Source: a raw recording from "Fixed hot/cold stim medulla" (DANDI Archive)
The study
The authors image neurons of live larval zebrafish by two-photon microscopy while the water flowing past is warmed and cooled, to ask how medulla neurons represent hot and cold.

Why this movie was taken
It is one of many; optical planes were recorded one after another, each during its own run of the same temperature sequence. This is plane index 1 of fish 91 (6 days old, nac -/-; Elavl3-H2B:GCaMP6s), aimed at the medulla, though neighbouring regions may be included. One grey panel: each small spot is a neuronal nucleus, brighter when its neuron is active. 171 frames, each a 6.3 s average, cover 0-1068 s, so fast events are blurred. Pixels 0.893 µm (field about 400 µm). Fixed contrast, light smoothing, no motion or bleaching correction; focus may drift, speckle is noise, and the picture may be rotated or mirrored. Approximate temperatures: 24.6 °C to 33 s; 19.8 by 80 s; 24.2 by 108 s; 28.7 at 168-198 s; 32.0 by 229 s, near 31.4 to 316 s; 19.7 by 417 s, 18.5 by 499 s; 24.2 by 552 s; 30.5 by 668 s, near 31 to 737 s; 25.8 by 816 s; 19.3 by 927 s; 26.8 by 1014 s; 25.3 by 1054 s; 27.3 at end.

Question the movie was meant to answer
Do any nuclei in this plane change brightness with water temperature, and if so, where and when?

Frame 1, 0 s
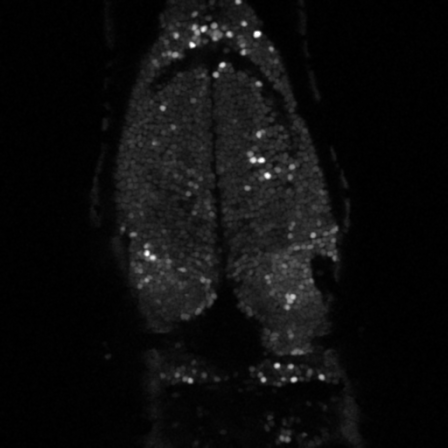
The living larval brain is at rest near 24.6 °C, with most neurons quiet and scattered cells possibly already active. Two halves packed with neurons flank a narrow midline cleft. Beyond a dark arc at the tapering end, and past the gap behind the rounded end, lie further groups of cells. Because GCaMP6s is tied to histone H2B, only nuclei glow; dark regions are probably neuropil, ventricle or space outside the brain. Other planes of this fish show the hindbrain, tapering toward the spinal cord inside the same outline. This is therefore most likely the medulla, with the tapering end caudal; the scarcity of neuropil suggests a level near its dorsal surface. The tissue past the rostral gap could be cerebellum or midbrain.

In other larval zebrafish work, trigeminal sensory neurons carry temperature to hindbrain circuits, whose cells can follow warming, cooling or the rate of change. Firing lets calcium into the neuron, and the nuclear sensor reports this slowly, over seconds. The alternating cold and warm water will test which cells here do so.

For now most nuclei are evenly dim. Bright ones gather at the tapering end, in the band past the gap and in small clusters that do not match across the midline. They may be spontaneously active or simply express more sensor, which one frame cannot separate.

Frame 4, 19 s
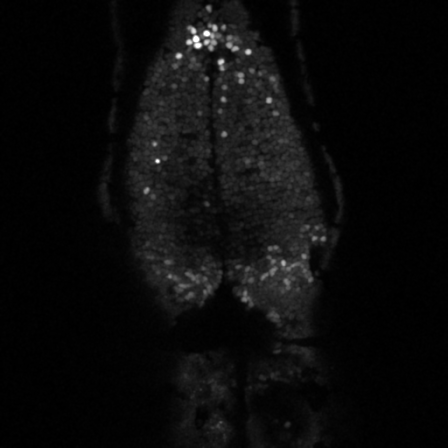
The fish is still in steady water near 24.6 °C, and most of this change comes from a different layer of brain entering focus rather than from neurons changing their firing. Over 19 s the outline narrows, the dark arc at the tapering end closes to a small midline gap, and the band of cells behind the rounded lobes drops out while another texture replaces it. Firing cannot move tissue borders, and a brain does not remodel this fast, so the tissue has probably shifted in depth.

The bright cluster in one half fades over about 13 s, and other nuclei appear beside the cleft. Calcium decay and new firing could contribute, but cells leaving and entering the plane explain both. The drift slows after 13 s: many bright nuclei at the tapering end and beside the cleft then hold their places. The 0 s frame is therefore a poor baseline for later responses.

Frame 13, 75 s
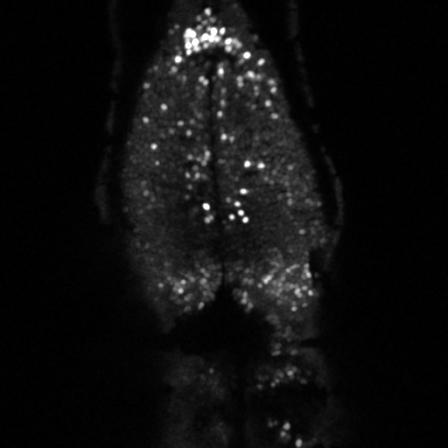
Many neurons become active as the water cools from 24.6 toward 19.8 °C, a candidate cold response, although one cooling cannot separate it from spontaneous firing or from arousal. At 25 s, before cooling, the tissue is quiet. By 38 s a few nuclei beside the cleft have brightened. Between 50 and 63 s recruitment spreads to the flanks of the tapering end, a pair of nuclei in the middle of one half, and small groups either side of the cleft toward the rounded end. The cluster at the tapering tip roughly doubles its signal, and nuclei in both rounded lobes grow brighter too, so the recruitment is broad. Nuclei of the tip cluster and the mid-half pair stay in place as they brighten, which favours calcium entry over drift.

The response is uneven: some early nuclei beside the cleft dim again by 57–63 s, so they may follow the start of cooling or have left the plane. Late newcomers are less certain, because the outline widens from about 57 s, the dark arc reopens and the texture behind the gap changes; depth is shifting again. Still, at 63 s the layout nearly matches 13 s, and the cleft groups are about four times brighter. Rewarming will test whether these cells switch off.

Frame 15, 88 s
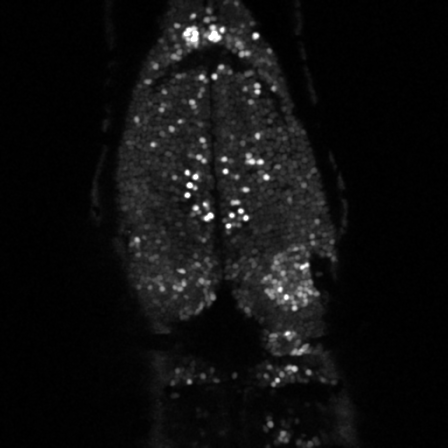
Neurons beside the cleft stay active, and a rounded lobe fires strongly, as the water reaches its coldest, near 19.8 °C, and begins to rewarm. The brain also shifts in depth again, so part of the new pattern is simply another layer. By 82 s the dark arc has widened and the band of cells beyond the gap has returned on both sides, which firing cannot cause. Yet most cleft nuclei recruited by 75 s are still bright, so the cold-associated population persists through the shift. In one lobe a dense patch of nuclei beside the dark hollow becomes bright; some were already rising at 63–75 s, so recruitment probably adds to the change of layer.

From 82 to 88 s the layer is nearly steady, so changes here say more about firing. One nucleus beside the cleft brightens clearly, while some on the flanks of the tapering end dim. The column of nuclei on the opposite side of the cleft and the groups nearer the rounded end stay bright. With water still cool and H2B-GCaMP6s slow to decay, this fits sustained cold activity or lingering calcium. The arc and band recall 0 s, which offers a rough baseline at this depth: the cleft groups were then mostly dim.

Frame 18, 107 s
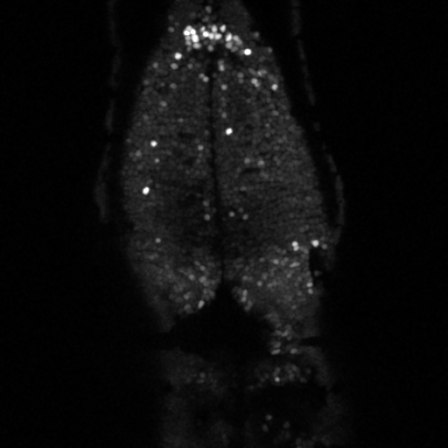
The cold-associated activity seems to subside as the water rewarms from 19.8 toward 24.2 °C, the switch-off expected of cold-responsive neurons. The best evidence is from 88 to 94 s: tissue borders barely move, yet many nuclei beside the cleft and in the dense lobe patch dim in place. The loss is uneven, with some nuclei fading sharply while the column opposite holds until after 94 s. Falling firing followed by slow calcium clearance would explain this, although a small change in depth could contribute.

From 101 to 107 s the dark arc closes and the band beyond the gap fades, so the layer is shifting again and the near-disappearance of the cleft groups cannot be credited to rewarming alone. Meanwhile, one lateral nucleus brightens from 94 s and another from 101 s. These could be warming-responsive neurons, but the second, like the bright nucleus beside the cleft at 107 s, may simply have entered the plane. The tip cluster stays bright, arguing against a brain-wide loss of activity.

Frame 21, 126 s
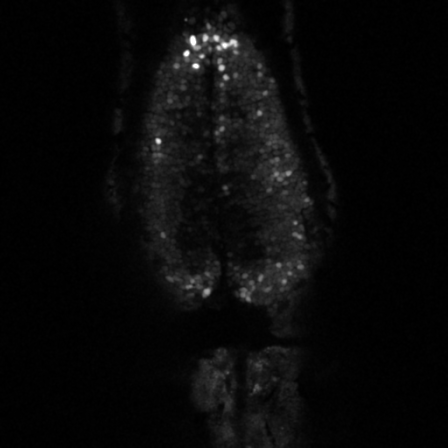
The brain keeps sliding through the focal plane while the water holds near 24.3 °C after rewarming, so the turnover of bright nuclei mostly reflects a different layer of neurons, with no clear temperature response. The paired halves narrow at every step, and the cell groups beyond the gap give way to two slimmer columns of tissue with a midline split, which firing cannot cause.

Single cells fit this reading. The bright nucleus beside the cleft and two lateral ones dim in place by 113 s and are lost by 119 s. A pair on the opposite side of the cleft and a cell farther along it brighten, peak at 119 s, then fade, as nuclei a few micrometres across would when crossing the plane. Slow calcium decay could add to the fading.

The 107 s suggestion that the lateral nuclei respond to warming is therefore weaker. Bright cells persist at the tip, although their pattern changes. The narrow layout resembles 19 s, so the shift may be partly reversible. It comes just after a warming ramp has ended, so a delayed thermal or mechanical settling of the fish and its mount is plausible.

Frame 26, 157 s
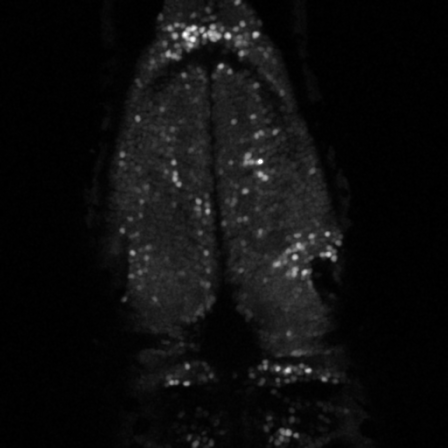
The brain swings back through the focal plane as the water, near 24.3 °C until 140 s, warms to about 27 °C, so most newly bright nuclei belong to another layer. Tissue borders barely move from 126 to 132 s, when one lateral nucleus dims in place; it is gone by 138 s as cells blur. Its firing may have fallen, but it could also be leaving the plane. The largest change comes from 144 to 157 s: the halves widen, the dark arc opens, the slim tissue columns give way to the band beyond the gap, and bright nuclei appear around a dark hollow in one lobe. Blur at 138 and 151 s suggests the fish moved within those averages, perhaps by struggling.

This layout recalls 82–88 s, but the bright lobe nuclei sit on the tapering side of the hollow, whereas the cold-phase patch lay farther toward the rounded end. They are therefore mostly different neurons, and their brightness now says little about the cold response. A slanting row beside the cleft also lights up just after the 151 s blur, so movement-linked firing is a candidate.

Wide and narrow layouts do not track temperature itself, but a delayed thermal settling combined with sudden movement could produce them.

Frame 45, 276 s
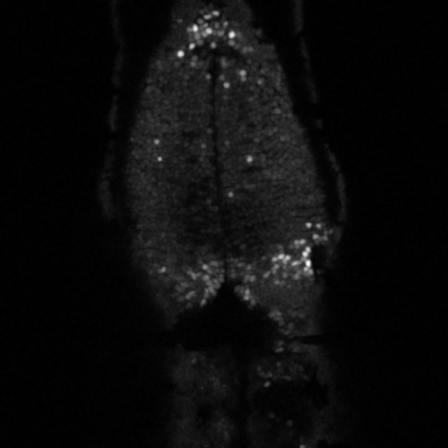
Groups of neurons fire in episodes here, probably linked to movement, because bright patches come and go at times when the tissue borders barely move. The lobe nuclei beside the dark hollow are bright at 157–163 s, weaker by 170 s, partly bright at 176–182 s, bright again at 214–226 s and dimmer by 239 s, with the hollow and cleft in similar places. Rows on both sides of the cleft are also bright at 176–182, 214–226 and 239–245 s.

These rises mostly follow smeared averages, such as 170 and 201 s, and then weaken over roughly 10–30 s. That suits bursts accompanying struggles, read out by the slow nuclear sensor. They occur on the warm ramps and in their wake, so rising temperature may trigger the movement, the firing, or both. A sustained heat code is less likely, because in still-warm water the cleft rows fade from 251 to 258 s while the layout stays similar.

The brain shifts layers at 195 s and again, strongly, by 276 s, so the new cells at the end of the cleft are not a heat response. Slight depth changes could contribute to the smaller fluctuations.

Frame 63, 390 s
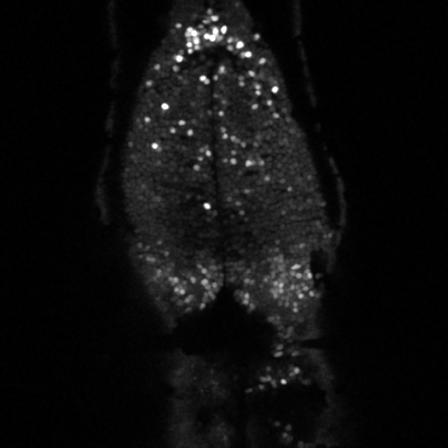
Cooling probably recruits many neurons here, the best candidate temperature response so far. First, in steady water near 31.4 °C, a burst lights nuclei along both sides of the cleft at 289 s, within one 6 s average and with almost the same layout as 283 s. By 295 s the brain has jumped to a wide layer, so movement probably accompanied the burst. It shows that cleft neurons can fire without cold. The brain shifts back around 308 s and then wobbles, notably near 327 s, before settling close to its 276 s positions.

As the water leaves its warm plateau after 316 s, more nuclei light up on the flanks of the tapering end, in the tip cluster and in both rounded lobes, with the cleft groups rising later, most clearly from 371 to 390 s, by roughly 23 °C. Several flank nuclei and one mid-half nucleus brighten or stay bright in place between 371 and 390 s, while most neighbours stay dim, which favours selective calcium entry over a uniform signal change. The same regions were recruited in the first cooling.

Some cells beside the cleft and in the lobes still swap identity, so slight depth changes contribute. The cold hold should separate responses to falling temperature from responses to cold itself.

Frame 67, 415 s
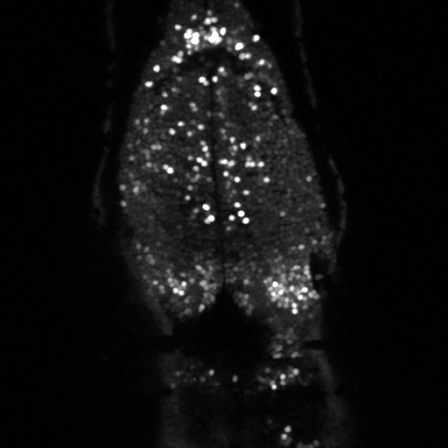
Cooling keeps recruiting neurons as the water falls from about 23 toward 19.7 °C, now strongly on both sides of the cleft. Opposite one steadily bright nucleus, several nuclei brighten in place frame by frame from 396 s, and partners appear beside it from 402 s. The groups reach half of their cold level near 22 °C and rise almost equally on the two sides. Gradual growth over some 20 s fits rising firing read out by the slow nuclear sensor, and suggests a paired population rather than stray cells.

Depth is not fully steady, though. Past the gap, slim tissue gives way to a cell band by 408 s, one flank bulges slightly, and two bright mid-half nuclei fade. Slow drift could therefore bring some of these cells into the plane, but recruitment so broad is difficult to explain that way.

The lobe patch near the hollow also grows throughout this interval. These nuclei lie mostly toward the rounded end, like the patch seen at 82–88 s, and not where the warm-phase burst cells sit on the tapering side of the hollow. The lobe therefore probably contains a cold-recruited group as well as the burst-prone one. Scattered nuclei in the opposite lobe brighten too.

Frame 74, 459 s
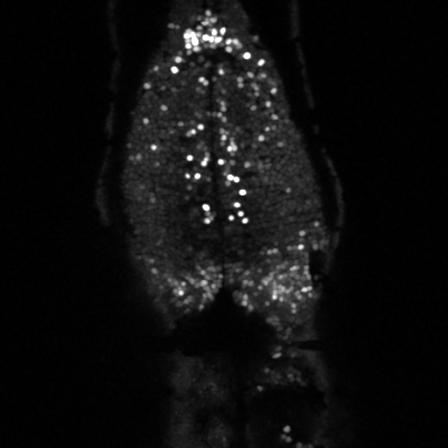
The neurons settle into a sustained cold hold, near 19 °C, but slow depth drift makes it hard to separate adaptation from cells leaving the plane. From 415 to 427 s borders and most bright nuclei stay put, so many cells keep their calcium high after the steep cooling has ended. From 440 s a mid-half pair, a short row lateral to the cleft and two flank nuclei fade over 10-20 s. That pace could suit neurons driven by falling temperature, with slow nuclear calcium decay. Yet the outline narrows, the cell band past the gap gives way to other tissue, and new nuclei appear beside the cleft, so drift probably explains much of the exchange.

Groups on both sides of the cleft, especially toward the rounded end, remain bright throughout, with no loss of average signal. They were dim before and early in the cooling, so they are strong candidates for sustained cold activity rather than tonic firing. The tip cluster also holds its raised signal. The lobe patch stays bright until about 440 s, then loses roughly a third of its signal by 459 s; partial adaptation or drift could each contribute.

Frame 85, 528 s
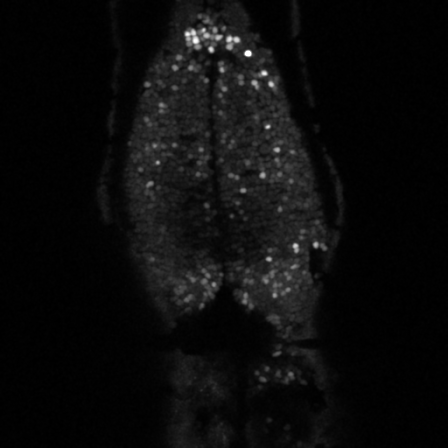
Neurons on both sides of the cleft now give the clearest temperature response so far: sustained activity in the cold that switches off soon after rewarming starts. From 459 to 503 s, as water settles near 18.5 °C, the paired groups stay bright in stable tissue. By 515 s several have dimmed, by 522 s the group has lost more than half of its signal, and by 528 s nearly all are faint, although the gap, cleft and outline barely move. Many faint nuclei remain where the bright ones were, so falling firing followed by slow nuclear calcium clearance explains this better than drift, although a small depth change by 528 s may contribute.

The half-way point comes near 21 °C, close to where the same groups had switched on during cooling, which suggests that they report how cold the water is rather than only its rate of change. The flank nuclei and the lobes fade over the same period, and the tip cluster dims partly. Meanwhile, nuclei beside the hollow brighten by 515 s, and scattered lateral nuclei by 528 s. Background tissue holds its brightness, arguing against general signal loss. These newcomers may respond to warming, but need a repeat.

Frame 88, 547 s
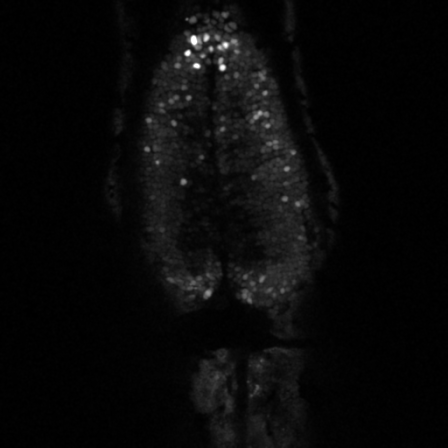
The brain slides to another depth as the water rewarms from about 22 to 24 °C, so most of the turnover reflects a new layer of neurons rather than a warming response. From 534 s the halves narrow, the arc near the tip closes and the cell band past the gap gives way to slim tissue columns. A lateral pair, a small lateral nucleus and two cells beside the cleft rise by 534–540 s and dim by 547 s. Fading that fast suits nuclei crossing the plane better than the slow nuclear sensor. The flank cluster that appears at 540 s is already partly fading.

Two nuclei beside the cleft's tip end stay in place and remain bright or brighten further by 547 s, so they are possible responders. A similar shift accompanied the first rewarming, so temperature probably contributes to the drift, with a delay, despite its occurrence in steady water. The cleft groups had lost most of their signal by 528 s, before the main slide, so their switch-off stands; only the last traces of it may be lost to drift.

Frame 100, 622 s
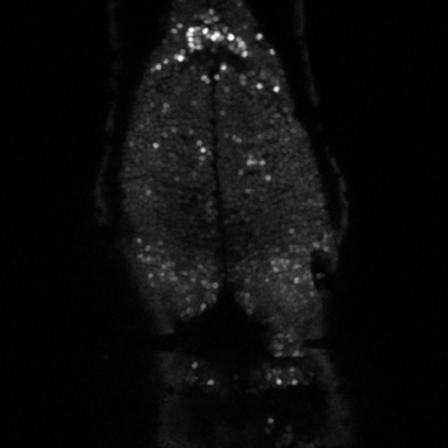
Some neurons probably change their firing while the water creeps only from about 24.2 to 25.1 °C, because the brain slips away, blurs at 572 s and returns by 584 s to nearly the layer seen at 547 s. The cleft, a fine crease in one half and several individual nuclei match, so the same cells can be compared. The flank cluster and lateral nuclei that were bright at 547 s are now dim, and a mid-half nucleus fades in place through 609 s. This fits activity falling after the rewarming, or the end of a spontaneous burst, so depth alone does not explain all of their fading.

From 597 to 609 s, about four nuclei on one flank near the tip brighten sharply while borders hold still. The temperature is almost steady near 24.8 °C then, so they are poor warming candidates; spontaneous or movement-linked firing is more likely. The cold-recruited cleft groups stay dark throughout, but this narrow layer does not show all of them. By 622 s the halves widen and the arc and cell band reappear, so the newly bright nuclei mostly belong to another layer.

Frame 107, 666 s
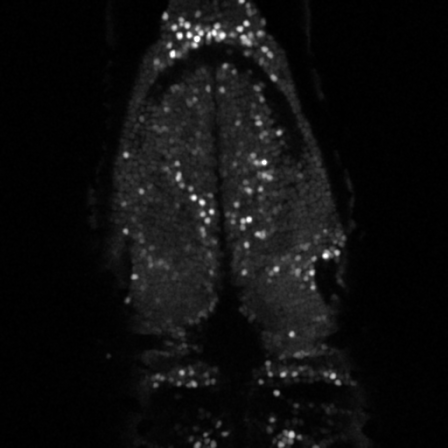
Neurons beside the cleft probably become more active as the water warms from about 25 to 30 °C, although the brain moves repeatedly between layers. The tissue smears at 628 s, shows a wide-arc layer at 635 s, has returned close to the 622 s layout by 647 s, smears again at 653 s, and is back in the wide-arc layer by 660 s. Jumps this abrupt suggest struggling more than slow thermal drift. Heat is known to promote swimming in larvae, but movement cannot be confirmed here.

The return allows comparison: at 635 and 666 s the arc, hollow and several nuclei broadly match. By 660–666 s a row of nuclei slanting toward the cleft is fuller and brighter, and more nuclei light up opposite. The same row was bright after smeared averages during the first warming, and here it again flares at 635 s, weakens by 641 s and returns after the next smear. That timing favours movement-linked firing over a simple heat code. Nuclei near the hollow also brighten, and already stood out at 647–653 s in the other layer, which favours firing over depth alone. Cleft groups were also bright in a similar layout at 82–88 s, in the cold, so heat selectivity is unproven.

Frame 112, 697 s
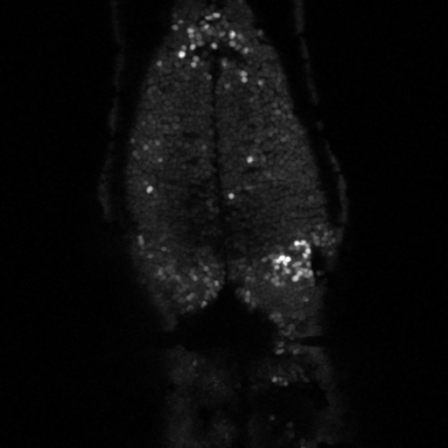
Neurons in both rounded lobes probably fire together here as the water holds near 31 °C, while activity beside the cleft subsides. From 666 to 672 s, tissue borders barely move, yet a short row in one lobe and the patch beside the hollow brighten at matching positions across the midline. This favours a coordinated burst over stray cells entering the plane, although a slight depth change could add to it. Steady water makes a response to the rate of warming unlikely; sustained heat, movement or spontaneous firing could each drive it.

The slanting row beside the cleft dims in place by 672 s and further by 678 s. Its rise at 666 s may therefore have been a transient response to the end of warming, or a movement-linked burst, rather than sustained heat activity.

By 685 s many cleft nuclei are gone, and by 691–697 s the outline narrows and the arc and cell band shrink, so another layer replaces this one. The patch by the hollow looks denser there, but its growth cannot be credited to firing alone.

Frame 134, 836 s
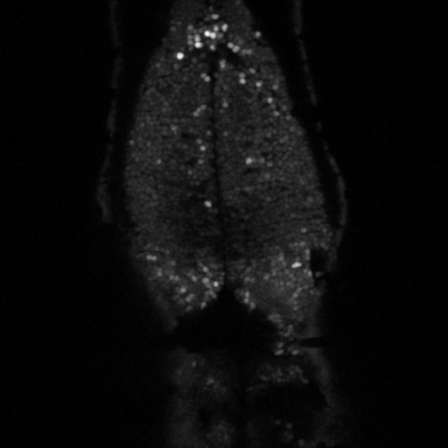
Cooling from 31 toward about 25 °C probably recruits neurons on one flank of the tapering end and in both rounded lobes, while the earlier lobe burst dies away. The brain jumps and smears around 748–754 s, when a few cleft nuclei appear briefly, so early changes are uncertain. Afterwards the outline and hollow settle: one flank nucleus is bright by about 770 s and a short chain from 792 to 836 s. Scattered nuclei in both lobes rise toward 816–823 s. A small column beside the cleft stands out at times, but the main cleft groups stay dim. Flank and lobe regions were also recruited in both earlier coolings, which strengthens the case for a response to cooling, beginning before the water is actually cold.

The burst patch beside the hollow already fades by 722 s, in steady warm water, and is largely gone by 766 s, so cooling did not start its decline. Ending activity and slow nuclear calcium clearance fit, though the elongated nuclei that emerge there suggest a slight depth change too.

A mid-half nucleus and a lateral nucleus alternate in brightness, probably because small depth wobbles swap them in and out of focus. The flank cells outlast these wobbles, favouring firing.

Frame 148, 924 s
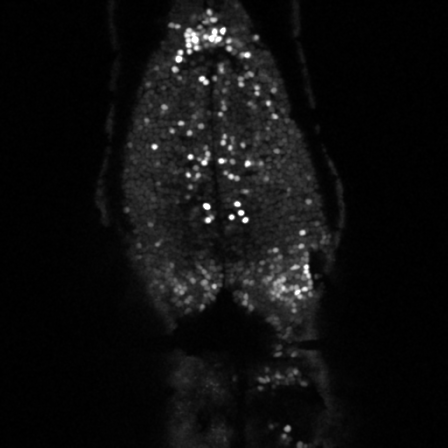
Neurons on both sides of the cleft are recruited as the water, near 24.5 °C until 870 s, falls to about 19.6 °C, which repeats the cold response of the previous cycle and strengthens it. Most stay quiet through 892 s, then light up by 898 s, near 22 °C, first and most strongly toward the rounded end. The layer also steps at 892–898 s, so the exact onset is blurred, but the signal goes on climbing to 924 s while the layer holds nearly still. The tissue at 924 s resembles 836 s, where most of these nuclei were dim. From 911 to 924 s borders hold still while matching groups across the cleft brighten in place, so rising calcium is the best explanation.

The onset matches the 21–22 °C at which the same groups rose in the earlier coolings, despite different cooling rates, which favours a cold threshold over a prolonged wait. The tip cluster, the flanks on both sides and both lobes strengthen too. The small column beside the cleft seen earlier fades by 867 s. In the lobe with the hollow, the cold-recruited nuclei toward the rounded end rise again, as in both earlier coolings; nearby burst-prone cells may add to the signal through arousal or movement.

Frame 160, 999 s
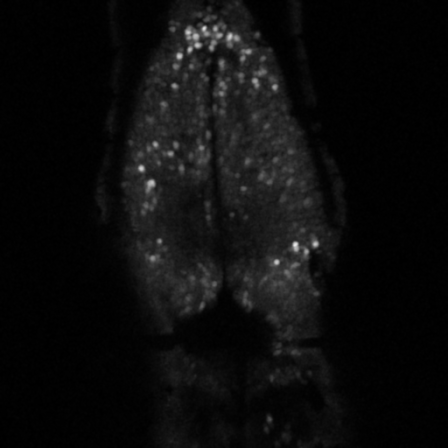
Neurons on both sides of the cleft peak in the cold and then switch off as the water rewarms, repeating the off-response of the previous cycle. From 924 to 936 s borders hold still while the cleft groups fill out and flank nuclei join, so recruitment continues around the coldest water. Most stay bright to 980 s, through a small depth wobble, while some flank and lobe nuclei weaken from about 955 s, perhaps by adapting or leaving the plane.

By 986 s the arc, hollow and outline again match 936 s. The water has only reached about 20.4 °C, and the cleft groups have lost about a third of their signal; the caudal members dim first, while those toward the rounded end stay bright. By 993 s, near 22 °C, more than half is gone. Falling firing followed by slow nuclear calcium clearance fits better than drift, and the half-way temperature agrees with the earlier switch-off near 21 °C. The rostral cells may decay more slowly or need warmer water to fall silent.

Nuclei beside the hollow and a lateral one opposite stand out at 986 s, as some did at 515 s: possible warming responders, though this patch is often active. By 999 s, near 23 °C, the tissue smears, probably through movement, so the final loss of the cleft signal cannot be credited to warming alone.

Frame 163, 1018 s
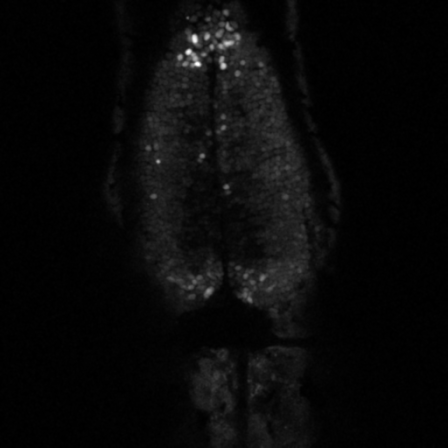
The brain slides through the focal plane again as the water reaches about 26.8 °C, so most of this turnover is a change of layer rather than neurons responding to warmth. From 1005 to 1018 s the halves narrow, the arc near the tip closes, the hollow disappears and slim tissue columns replace the cell band past the gap. Two mid-half nuclei and one opposite stand out at 1005 s but are lost or faint by 1011 s, too fast for slow nuclear calcium clearance alone. The nuclei beside the hollow leave with it, so their possible warming response cannot be followed.

A small lateral nucleus and a pair beside the cleft keep their places from 1011 to 1018 s, so they may be active, but they have no earlier baseline in this layer.

A similar narrowing accompanied both earlier rewarmings out of the cold, so the motion recurs at the same stage of the temperature sequence. Delayed thermal expansion or settling probably contributes, alongside sudden movement.

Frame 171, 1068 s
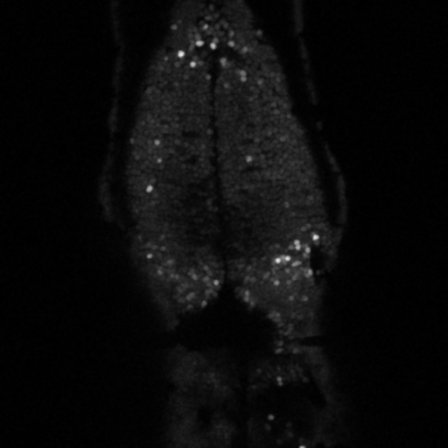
The brain slips further through focus until about 1024 s, holds a quiet narrow layer while the water eases from about 27 toward 25.3 °C, then swings part of the way back to the wide layout by 1062–1068 s as the water warms again. A pair of nuclei beside the cleft fades between 1024 and 1037 s while borders barely move, so falling activity is plausible. From 1037 to 1049 s few nuclei outside the tip and rounded ends are bright, so this layer shows no clear response to the mild cooling.

The widening begins during or just before renewed warming, so the shifts do not follow temperature instantly; another plane of this fish makes most of the same slow swings on the same schedule, which favours a delayed thermal or mechanical effect. From 1062 to 1068 s the row beside the hollow brightens strongly on one side only, probably another burst, helped by continuing drift.

Overall, cold recruitment near the cleft, on the flanks, in the lobes and at the tip, with switch-off on rewarming, is the well-supported temperature response; heat-phase bursts look tied to movement, and a direct warming response remains unproven.

